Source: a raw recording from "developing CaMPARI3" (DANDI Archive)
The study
CaMPARI is a calcium sensor that violet light converts permanently from green to red while calcium is high. Its fluorescence also dims reversibly on binding calcium, the opposite sign to GCaMP. Candidate variants were expressed in mice with viral vectors and compared by two-photon imaging.

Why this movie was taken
It is one of many recordings made to compare variants in living cortex. Mouse phpV9-6 (P60) received CaMPARI1 variant 9 by retro-orbital injection of a PHP.N-capsid virus. Visual cortex, 70 µm deep by the recording's name, was imaged at 950 nm during visual stimulation; stimulus type and timing are not stored, and no violet-light times are given. Left: fluorescence. Right: same area, fall below each pixel's 85th percentile in this clip, in noise units (1 black, 12 white); dimming looks white. Faint flickering mottle is noise; movement, bleaching, stray light or vessel shadows can also show. No motion or bleaching correction unless stated. The 59.6 s clip has 150 frames, 0.4 s apart, each averaging 12 raw frames (30 Hz), smoothed in time and space, more on the right. It is a 172 × 172 px crop of a 512 × 512 field, enlarged twofold; crop and excerpt were chosen using the authors' traces, so not at random. Scale unknown.

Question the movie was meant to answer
Does this variant's fluorescence change in the living cortex during visual stimulation, and if so where, when and how strongly?

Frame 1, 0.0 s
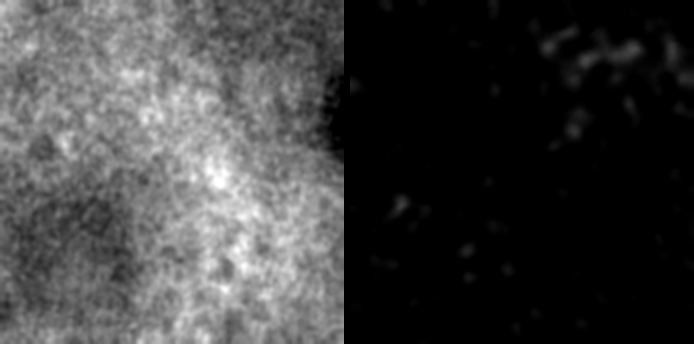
The tissue here is superficial visual cortex of an awake or anaesthetised mouse (the state is not given). At 70 µm it is probably mostly layer 1, where apical dendritic tufts of deeper pyramidal cells, incoming axons, scattered interneurons and glia interweave. The virus, delivered through the blood, has spread CaMPARI widely: fluorescence forms a continuous, grainy neuropil. The clearest discrete structure is a small bright arc with a round dark hole beside it, just above the broad dim region; it could be cytoplasm around a nucleus that excludes the sensor, as with nuclear-export-tagged CaMPARI, or neuropil around a capillary. The nearly black pocket at one edge is probably a blood vessel, which would contain no sensor. The dim region on the opposite side may be the shadow of a vessel above or simply sparser expression.

When visual input drives spikes and synaptic currents, calcium enters through voltage-gated channels and NMDA receptors, binds the sensor's calmodulin and dims it. Pumps and buffers then lower calcium, and fluorescence should recover. The experiment asks whether this variant reports that cycle in the living brain.

At the start most of the neuropil sits near its bright, calcium-low level, with little dimming across the map. Weak, irregular patches cluster near the presumed vessel, and one lies in the dim region. They could be local calcium in dendrites or axons, but vessel pulsation or tissue movement would look similar, and one frame cannot separate these.

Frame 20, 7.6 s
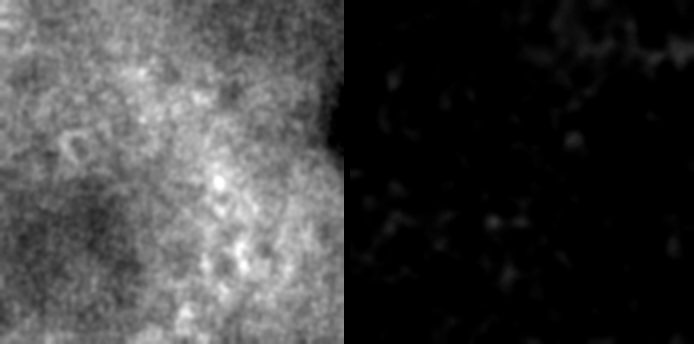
The neuropil stays close to its calcium-low, bright state for these 7.6 s, apart from one brief, shared dip. Between about 2 and 4 s brightness falls by roughly 2% in every part of the tissue, then mostly returns by 5.5 s. Because all regions fall together, and brighter tissue loses more, random noise is excluded. A calcium rise shared by the whole neuropil would do this, and neuropil calcium in mouse V1 is known to be coherent over at least 200 µm (PMC5519560, layer 2/3). A common change in laser power, blood absorption or tissue depth would do the same, and without stimulus times the dip cannot be called visual.

The weak band near the presumed vessel persists in nearly the same place throughout, changing only in detail. A brief burst of neuronal calcium would normally be cleared within seconds, so this more likely reflects a slow change in vessel calibre, its shadow or tissue position, although sustained calcium in local processes remains possible.

The small bright arc now looks more like a ring with a dark centre. It shows no dimming of its own.

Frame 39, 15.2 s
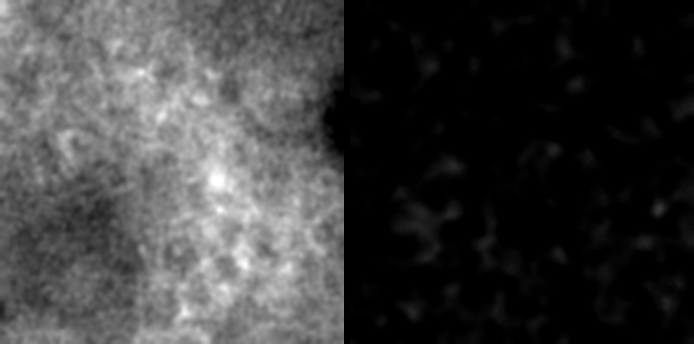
The neuropil still shows no convincing visually driven response. Dimming stays weak and never builds into a coherent rise and recovery, so calcium probably remains near baseline, or its changes are too small for this variant to report here.

The weak dimming near the presumed vessel breaks up after about 10 s, partly returns at 12.8 s and is largely gone by 14 s. It is therefore less persistent than the last note suggested: the tissue there is slowly brightening. From 11.2 s, faint patches appear in and around the dim region, but they change place from frame to frame. Local calcium in different processes could do this, yet noise is at least as likely.

The small ring looks open in some frames and closed in others, but its contrast and position hold steady within noise, and the fine texture of the neuropil is unchanged since the start. The tissue therefore stays in the same focal plane over this stretch, which makes it a useful quiet reference.

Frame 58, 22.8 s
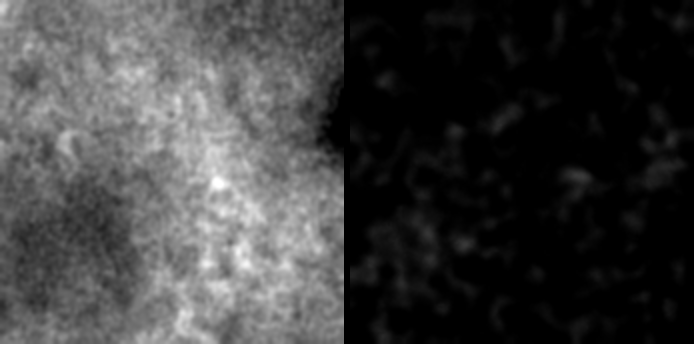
The neuropil again shows no convincing visually driven response: dimming stays near the noise level and never rises and recovers as one event. Faint patches in and beside the dim region keep changing place and shape between 15.2 and 21.6 s, as noise would. Brief calcium signals in different fine processes cannot be excluded, but nothing repeats at one site to support them.

By 22.8 s a slightly broader weak dimming lies in the dim region, with small patches beside the presumed vessel and at the brightest spot. The spot has shifted by a very small amount since about 21 s and dims mainly on the side it left, by some 3%. Calcium binding would dim a structure in place. From about 19 to 20 s the fine texture between the spot and the vessel also starts to depart from its earlier pattern, while the ring begins to lose a little contrast. Together these are the first real signs that the tissue is moving slightly through focus.

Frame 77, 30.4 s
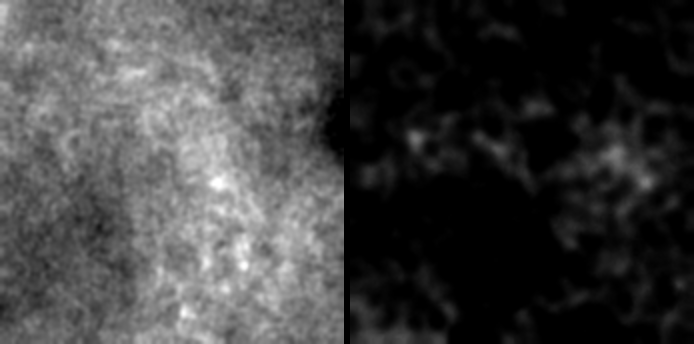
The neuropil between the brightest spot and the presumed vessel now dims as one broad patch, the most coherent local change so far. It has slipped by about 3% since the quiet early period, then falls a further 2% from 29 s, while staying modest against the noise. A shared calcium rise in dendrites and axons, perhaps visually driven, could dim CaMPARI this way over a couple of seconds, but without stimulus times or a recovery it is only a candidate.

The surrounding tissue argues for caution. The dim region and its inner border lose their scattered dimming by about 29 s and brighten by some 2 to 3%, while a thin strip of neuropil above them stays weakly dimmed. Such opposite changes side by side fit a moving vessel shadow or tissue shifting in depth better than a common calcium signal. The ring keeps its outline but has lost about a quarter of its early contrast, gradually and without recovery, as expected if it is slowly leaving focus.

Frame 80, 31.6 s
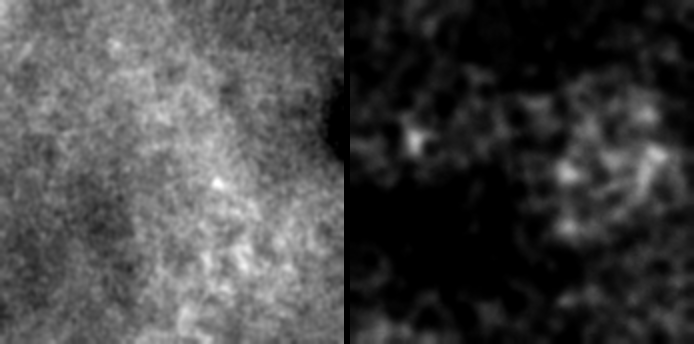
Nearly all the neuropil now begins to dim together, and the patch between the brightest spot and the presumed vessel dims most. The patch loses a further 2.5 to 3% between 30.4 and 31.6 s, fastest after 31.2 s; tissue below it, above it and beside the vessel loses about 1 to 3% at the same moment. This concerted fall rules out random noise. A calcium rise shared across dendrites and axons and strongest in one patch could produce it, but so could a change in blood absorption, tissue depth or illumination. The several foci and the short strand within the patch may be single processes or noise riding on the broad fall.

The dim region is the exception and shows no dimming at all, so a uniform loss of laser power cannot be the whole cause.

Movement also contributes. The ring's contrast is down by about a third as a focus of dimming grows on its wall, which could mean calcium in that cell or the ring leaving focus. The brightest spot shrinks and shifts very slightly, with a focus on the flank it left.

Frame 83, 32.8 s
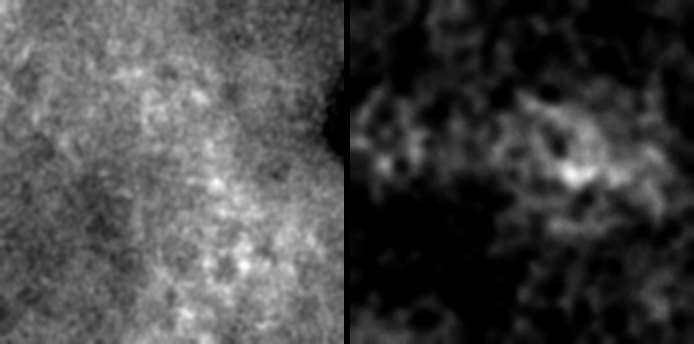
The shared dimming reaches its deepest point at about 32.0 to 32.4 s and then begins to lift. The neuropil between the brightest spot and the presumed vessel is then about 10% below its early brightness and 7% below its level at 28 s, while most other tissue has dropped 3 to 5%; only the dim region is spared. By 32.8 s the vessel side of the patch and the lower neuropil are already recovering, whereas tissue beside the brightest spot is not. If this is calcium, many processes loaded together within about a second and some are clearing it first. Surface vessels can produce comparable falls without calcium: gratings dim even calcium-insensitive GFP in mouse V1 (PMC12119086, layers 2/3 and 5).

Small displacement explains some of the detail. The strongest dimming hugs one flank of the brightest spot, which has shifted very slightly the other way and become smaller. At the ring the focus splits into shifting patches, but the ring's contrast stays low rather than recovering with the patch. That separates the slow loss at the ring from this briefer, shared event.

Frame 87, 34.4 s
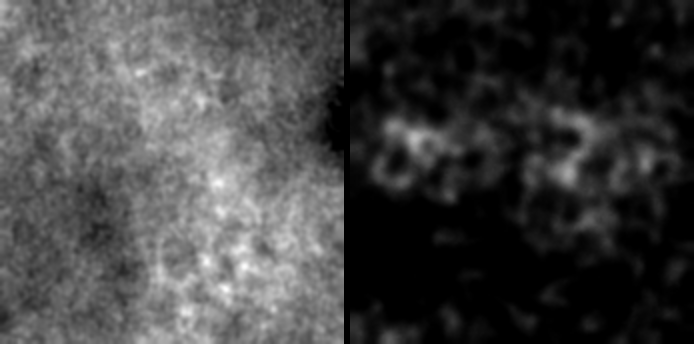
The neuropil between the brightest spot and the presumed vessel begins to recover. It regains about 3% between 32.8 and 34.4 s, with a thin curved strand, a focus at the brightest spot and scattered spots remaining. The lower neuropil rises by about 2% in step with it and is almost back to its level before the dip. If calcium caused the shared dimming, pumps and buffers would now be lowering it and CaMPARI releasing it, giving a rise and partial fall over about 4 s. A passing change in blood absorption, depth or illumination would recover in step as well.

Two areas do not follow. The dim region, which never dimmed, brightens by a further 1 to 2%. The ring above it instead dims slightly more from 33.6 s, as a knot and loop on its wall, and its contrast stays about a third below the early level. Activity in that cell or process is possible, but a loss that outlasts the shared dip by seconds fits the ring having moved partly out of focus. The patch also stops short of full recovery, so part of its dimming may be lasting.

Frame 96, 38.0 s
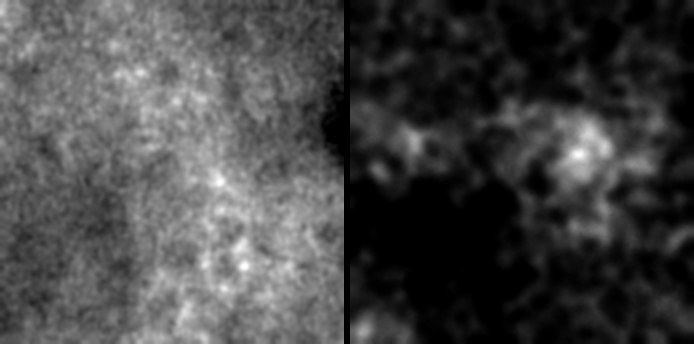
The neuropil between the brightest spot and the presumed vessel dims again instead of completing its recovery. It brightens until about 36 s, leaving mainly a small focus and short tail beside the spot, then loses about 4% by 38.0 s as the dimming broadens and becomes compact and strong. This second fall is more local than the first: the lower neuropil drops by about 2%, and most other tissue hardly changes. A second round of activity could reload local dendrites and axons with calcium and bind CaMPARI again; two falls centred on nearly one area favour a real local cause over noise.

The ring above the dim region eases by only about 1%, within its scatter, so it takes no clear part in either direction.

Slippage through focus explains this fall less well than it explains the ring. The fine texture of the patch is the same before and during the dimming, and bright and dark parts lose about the same fraction, as expected if one smooth change passes over fixed tissue. Neuropil calcium would look like that, and so would a vessel shadow. The dark pocket's edge has begun to advance slightly into the tissue, which favours the shadow a little.

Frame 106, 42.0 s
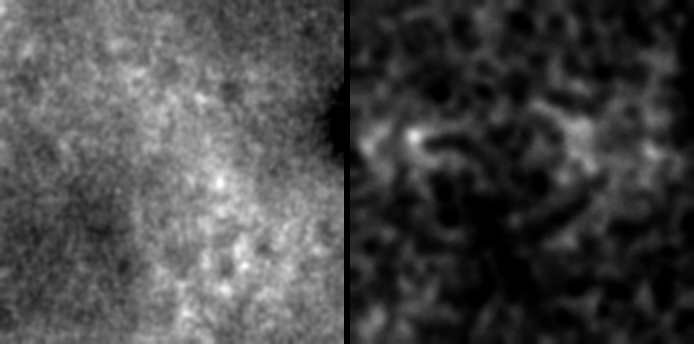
The neuropil between the brightest spot and the presumed vessel reaches its lowest level at about 38.8 s, 11% below the early period, and then recovers part-way. The dimming first spreads toward the vessel at 38.8 to 39.2 s, with strands and a broad lobe, then lifts by about 3 to 4% by 40.8 s; a branched residue remains at 42.0 s. From first fall to recovery this takes about 4 s. Calcium entering and then being cleared from local dendrites and axons would fit, and the texture of the tissue again stays the same, so gross refocusing is unlikely.

A vascular cause is as plausible. The lobe overlies the darker tissue beside the vessel, whose sharp border with brighter neuropil softens as the dimming fades, and the dark pocket is slightly wider than before. The dimming is deepest some way from the pocket and weakens toward it, however, so a shadow would have to come from a vessel above rather than from the pocket's own edge.

From about 39 to 42 s the dim region loses 4 to 5% in one smooth step, just as the patch recovers. A dark shading moving from one area to another would produce such opposite changes, and they argue against one shared visual response.

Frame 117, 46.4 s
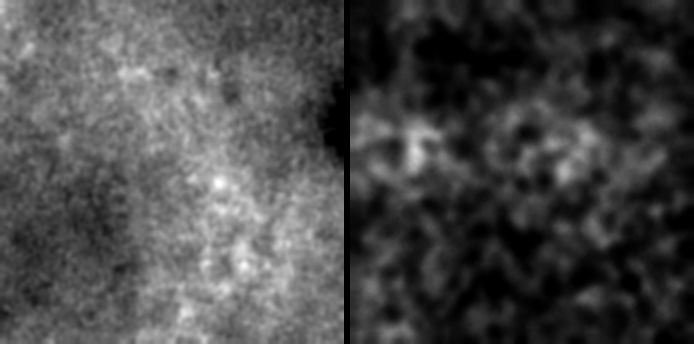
The neuropil between the brightest spot and the presumed vessel makes no further large change. Its residue thickens toward the vessel at 43.6 to 44.0 s, shrinks to a compact core by 44.8 s and is looser and patchier at 46.4 s, but the patch as a whole dims by only about 1% before brightening again. If this is calcium, modest activity is reloading processes that had not fully cleared. A change this small barely exceeds the patch's own scatter in the quiet early period, so it cannot be counted as a secure third event.

The focus on the ring above the dim region swells and weakens at about the same time by less than 1%, again within scatter. The two areas therefore give no real evidence for or against shared synaptic input.

What persists is the lasting part of the change. The ring stays about a third below its early contrast, and the dim region remains about 5% darker after its earlier step. Brief calcium signals would have cleared by now, so these levels are more likely set by tissue position, shading or bleaching. A visual response remains unproven.

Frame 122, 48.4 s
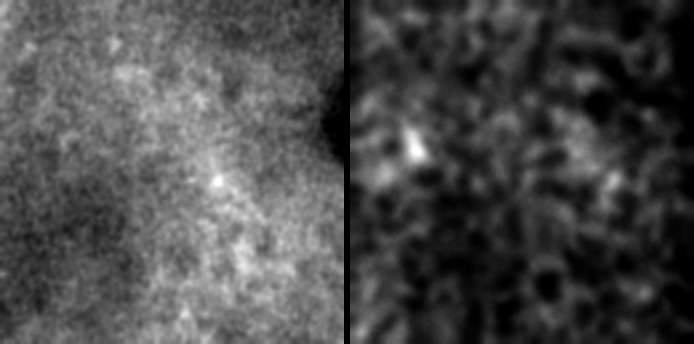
The upper neuropil, far from the vessel, now fades by 2 to 3% between 46.4 and 48.4 s, the broadest change of this stretch. It falls smoothly and has not recovered, and tissue between the brightest spot and the ring falls with it. A slow calcium rise across many processes is possible, but a lasting, even loss fits bleaching, shading or a small depth change better.

The sharpest spot of dimming sits on the wall of the ring itself, where a branched knot condenses into one slanted, compact focus by 48.4 s. Calcium building in that cell or process would dim it in place. However, the excursion is only 2 to 3% and no larger than the momentary scatter of ordinary tissue here, on top of a loss that began long before. It is therefore not secure evidence for a calcium event.

Between the brightest spot and the vessel, the neuropil dims by about 1% around 46.8 to 47.6 s, then brightens again to a diffuse residue with a small focus on its lower flank. The areas again fail to change together, so no common visual response emerges.

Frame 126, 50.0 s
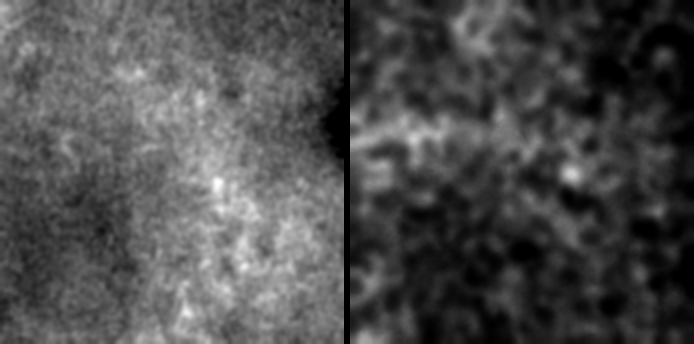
The ring above the dim region regains a little brightness on its wall. Its dimming stays strong to 48.8 s, shifts to the upper end at 49.2 s, and by 50.0 s has weakened into a branched residue within a thin band running across the neuropil, while the bright arc becomes clearer in the same place. Calcium clearing from that process would restore CaMPARI in this way. So would a slight return toward focus, and the change is too small to separate from noise. The upper neuropil, in contrast, fades by a further 1% and shows no recovery.

Beside the vessel, the broad dimming breaks up and leaves a compact focus by 50.0 s. It lies just above the brightest spot, which has shifted very slightly the opposite way since 48.4 s, and tissue just below shows almost no dimming. That pairing is expected from displacement, whereas calcium would dim the spot in place. Movement is the more likely cause of this focus.

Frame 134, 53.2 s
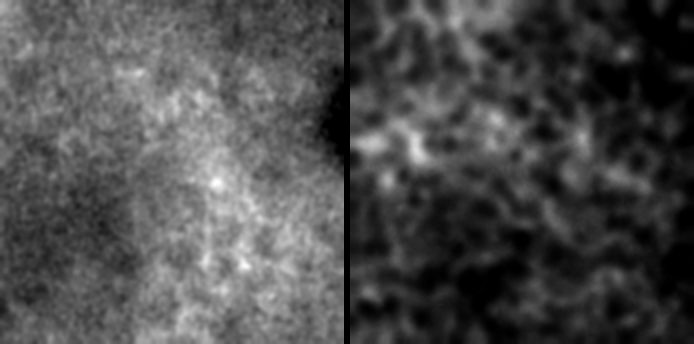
The ring above the dim region shows no net change over these 3 s, although its dimming keeps changing shape. A branched residue spreads into a diffuse patch by 51.2 to 51.6 s, then condenses by 52.8 s into a slanted strand with smaller foci nearby, still present at 53.2 s. The strand is the wall of the ring itself: the arc is clearest at 51.2 s and fades as the strand forms. Calcium would dim a process in place like this, but so would the arc slipping in and out of focus, and the swing is close to the noise.

The neuropil between the brightest spot and the vessel continues its slow recovery, gaining about 1% by 53.2 s to reach its brightest level for many seconds. The focus just above the spot fades by 51.2 s, while a short crescent appears below it, beside dark-centred bright fragments, and is gone by 52.8 s. A brief local calcium rise is possible, yet neither is strong enough to tell from noise or a slight shift of the spot. No common visual response emerges.

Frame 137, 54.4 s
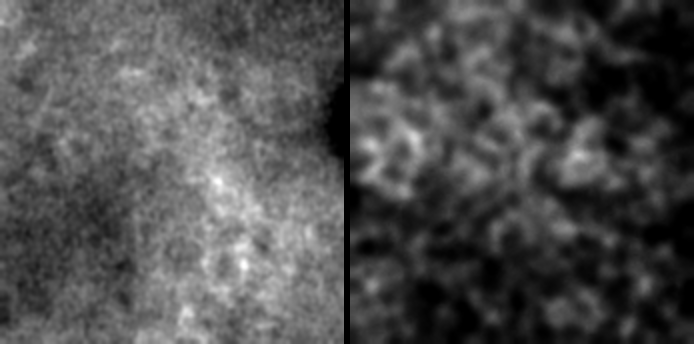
The neuropil between the brightest spot and the presumed vessel dims again, though only by about 1 to 2%. Weak foci there merge from 53.6 s into a modest, compact patch by 54.0 to 54.4 s, closest to the spot. Across the field, the slanted strand on the ring's wall concentrates at its upper end at 54.0 s, then weakens into an irregular loop as the arc regains a little contrast. Calcium loading in one set of processes while another begins clearing would bind and release CaMPARI in this order, but both changes are within about two to three times the quiet-period scatter, so the order itself proves little.

Weak dimming also forms a mesh between them. It reflects the slow fading of the upper and central neuropil, now 6 to 8% below its early level, more than any new event. Fine structures such as the dark-centred ring in the lower neuropil look sharper or softer from frame to frame, but the overall texture has been stable for several seconds, so no fresh movement is needed to explain this interval. No visual response is established.

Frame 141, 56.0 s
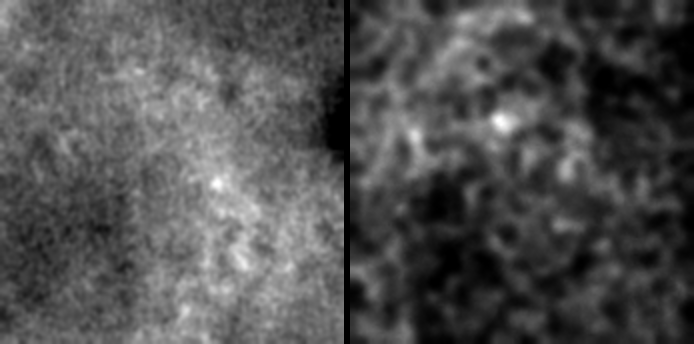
A small site in the neuropil, between the brightest spot and the area above the dim region, now dims as a new compact focus. It appears at about 55.2 s and strengthens in place to 56.0 s, becoming the strongest dimming in the map; the site loses about 3.5% from 54.4 s while tissue around it loses less than 1%. Calcium loading in a single dendritic segment, or in a small cell or cluster of boutons, would bind CaMPARI this way. However, the site held a bright spot early in the recording that has faded in steps since about 46 s, so this may be the latest step of one small structure leaving focus. No recovery has been seen yet.

The two older sites change little. The patch near the vessel breaks into a residue and brightens slightly, and the loop on the ring's wall opens into an inverted V, then shrinks to a small focus with a tail, without a measurable change in the site's overall brightness. No field-wide visual response appears.

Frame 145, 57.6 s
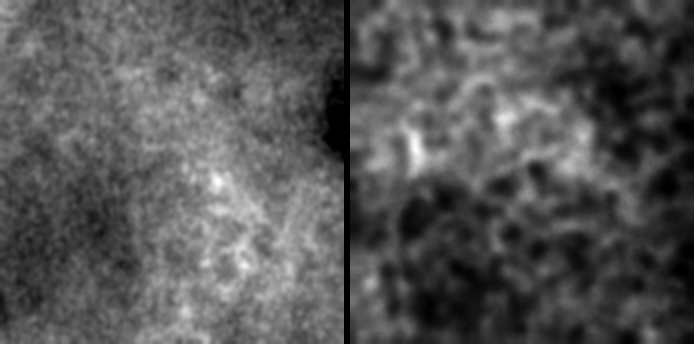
The compact site between the brightest spot and the area above the dim region stays dimmed rather than recovering. Its focus looks strong to 56.8 s and fainter by 57.6 s, but the site's own brightness remains about 13% below its early level, within half a percent throughout. The focus stands out less mainly because the tissue around it now fades by 1 to 2%. A brief calcium rise should be followed by release of calcium from CaMPARI and a return of fluorescence; a step that holds for 2 s could still be sustained calcium, but fits a small structure leaving focus at least as well.

The neuropil around it dims as one band. On the wall of the ring above the dim region, the small focus lengthens into a strong strand by 57.6 s as the bright arc fades, while weak dimming joins the two sites and reaches toward the vessel. Shared synaptic input could load this band. It ends against lower neuropil that barely dims, however, and no stimulus time is known, so slow shading or a depth shift remains as likely and a visual response is still unproven.

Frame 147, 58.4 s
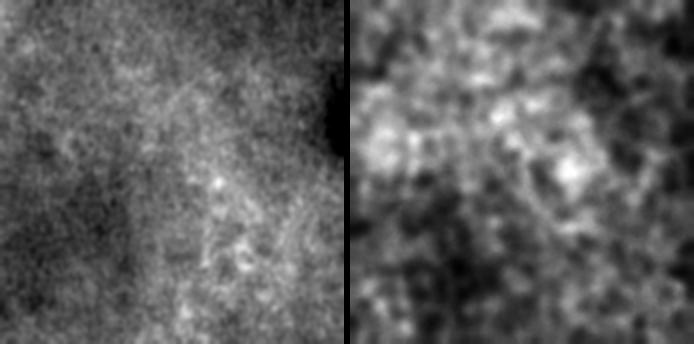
The whole tissue now dims together, for the third time in the recording. Between 56.8 and 58.4 s every region, including the lower neuropil and the dim region, loses about 2 to 3%, so the abrupt boundary in the last note softens. A calcium rise shared by dendrites and axons could do this, as neuropil calcium is widely coherent in mouse V1 (PMC5519560, layer 2/3). But all tissue falls at the same moment and roughly in proportion to its brightness, as it did near 4 s, which a change in illumination, blood absorption or depth would produce equally well.

Within this fall the strongest focus forms at the upper edge of the brightest spot and builds from 57.6 to 58.4 s, with a curved strand below and to one side. The spot becomes clearly smaller but hardly moves, which fits local dimming or defocus better than sideways slip. The dark pocket beside the vessel is also slightly wider, as a dilating vessel might be. On the ring, the strand fades into a diffuse patch without a measurable change in brightness, and the compact site between these areas stays dimmed. A visual response is still unproven.

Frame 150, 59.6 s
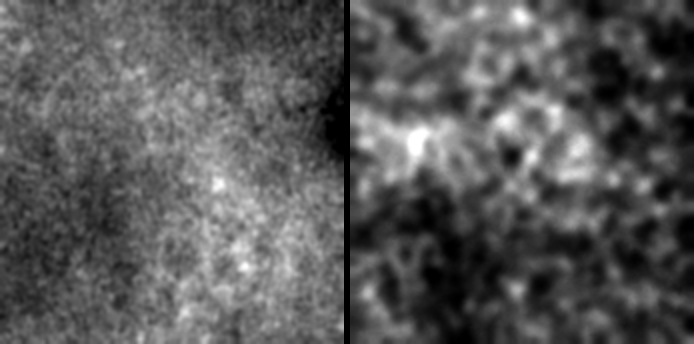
The widespread dimming begins to lift. From 58.4 to 59.6 s the lower neuropil regains about 2% and the tissue as a whole about 1%, so this shared dip, like those near 4 and 32 s, lasts only 2 to 3 s. The focus at the upper edge of the brightest spot breaks into weaker pieces as the spot brightens by about 2% and widens a little. Calcium clearance could restore CaMPARI there, but a return of light or focus explains the same change, and the last frames are noisier, so their fine pattern of foci should not be read closely.

The ring above the dim region does the opposite. One strong focus condenses on its wall by 59.2 s, still present at 59.6 s, as the arc fades, and the site loses another 2% while tissue around it recovers. Calcium loading in that cell or process would dim it in place, yet drift in depth would too, and the clip ends before any recovery. The compact site between these areas also remains dimmed.

The clip therefore ends with the upper and central neuropil lastingly darker than at the start and with brief dips superimposed. Calcium could contribute, but without stimulus times or a calcium-insensitive reference no visual response is established.

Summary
Layer 1 neuropil, the likely tissue here, is a mesh of dendrites, axons and glia. Activity should let calcium into neuronal processes, where it binds CaMPARI and dims it; pumps then clear the calcium and fluorescence recovers. Three kinds of change occur. First, nearly all the tissue dips together by 2 to 3% for a few seconds near 4, 32 and 58.4 s. Second, a patch between the brightest spot and the vessel dims more than the rest: about 7% from 28 to 32.4 s, during the second shared dip, and about 4% again from 36 to 38.8 s, with partial recovery by 35 and 41 s. Third, there is slow loss without recovery: the field falls about 8 to 9% over the clip, mostly after 20 s, most in the upper neuropil and least beside the vessel. A small ring above the dim region loses a third of its contrast between about 20 and 32 s and keeps its shape, and the dim region drops 4 to 5% between 39 and 42 s. Sideways movement is very small and the texture mostly persists, but it shifts slightly between 19 and 32 s, so a small depth drift probably occurred. Bleaching or shading may add to the loss.

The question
The movie answers partly. Fluorescence did change, modestly and over seconds: about 2 to 3% in the shared dips and 4 to 7% in the patch near the vessel, as fractions of recorded brightness (the dark level is unknown, so true fractions could be larger). The clearest frames are 31.6 to 32.8 and 38.0 to 38.8 s. The many small foci on the ring near 41, 48.4 and 53 s are no larger than the momentary scatter of ordinary tissue. The site that dims from 55.2 s takes a step down without a true recovery.

Whether these changes report calcium is not established. The fall and rise around 38 s is the best candidate: the texture is preserved and bright and dark parts dim alike. Neuropil calcium fits, but so does a vessel shadow, and gratings dim even calcium-insensitive GFP in mouse V1 (PMC12119086). Without stimulus times, no change can be called visual. For comparison, in another recording of the same variant (different mouse, 100 µm) one labelled cell dims by about 16% in place and recovers within about 3 s while its surroundings change by about 2%. Nothing that clear happens here. The movie therefore neither shows a visual response nor proves that this variant lacks one.

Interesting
1. The ring above the dim region fades slowly and stays faded. The round dark hole beside it remains, and the repeated foci there are the ring's own wall. A lasting loss that keeps the shape fits a small depth shift better than brief calcium signals (moderately sure). Motion-corrected volumes with a calcium-insensitive second label would test this.

2. The shared dips hit almost all tissue at once, yet the dim region escapes the one at 32 s. That exception argues against a simple loss of laser power, and leaves shared neuropil calcium, blood absorption or depth (unsure which). Recording body movement, stimulus times and a second label would separate these.

3. The patch near the vessel dims around 38 s while the dark pocket's edge advances slightly, from about 37 to 44 s, and the dim region darkens as the patch recovers. Slow changes in vessel calibre could move a shadow across the neuropil, or local activity could change both (low confidence; the pocket did not widen measurably at 32 s). Imaging vessel diameter with a plasma dye alongside CaMPARI, with timed stimuli, would show which change comes first.

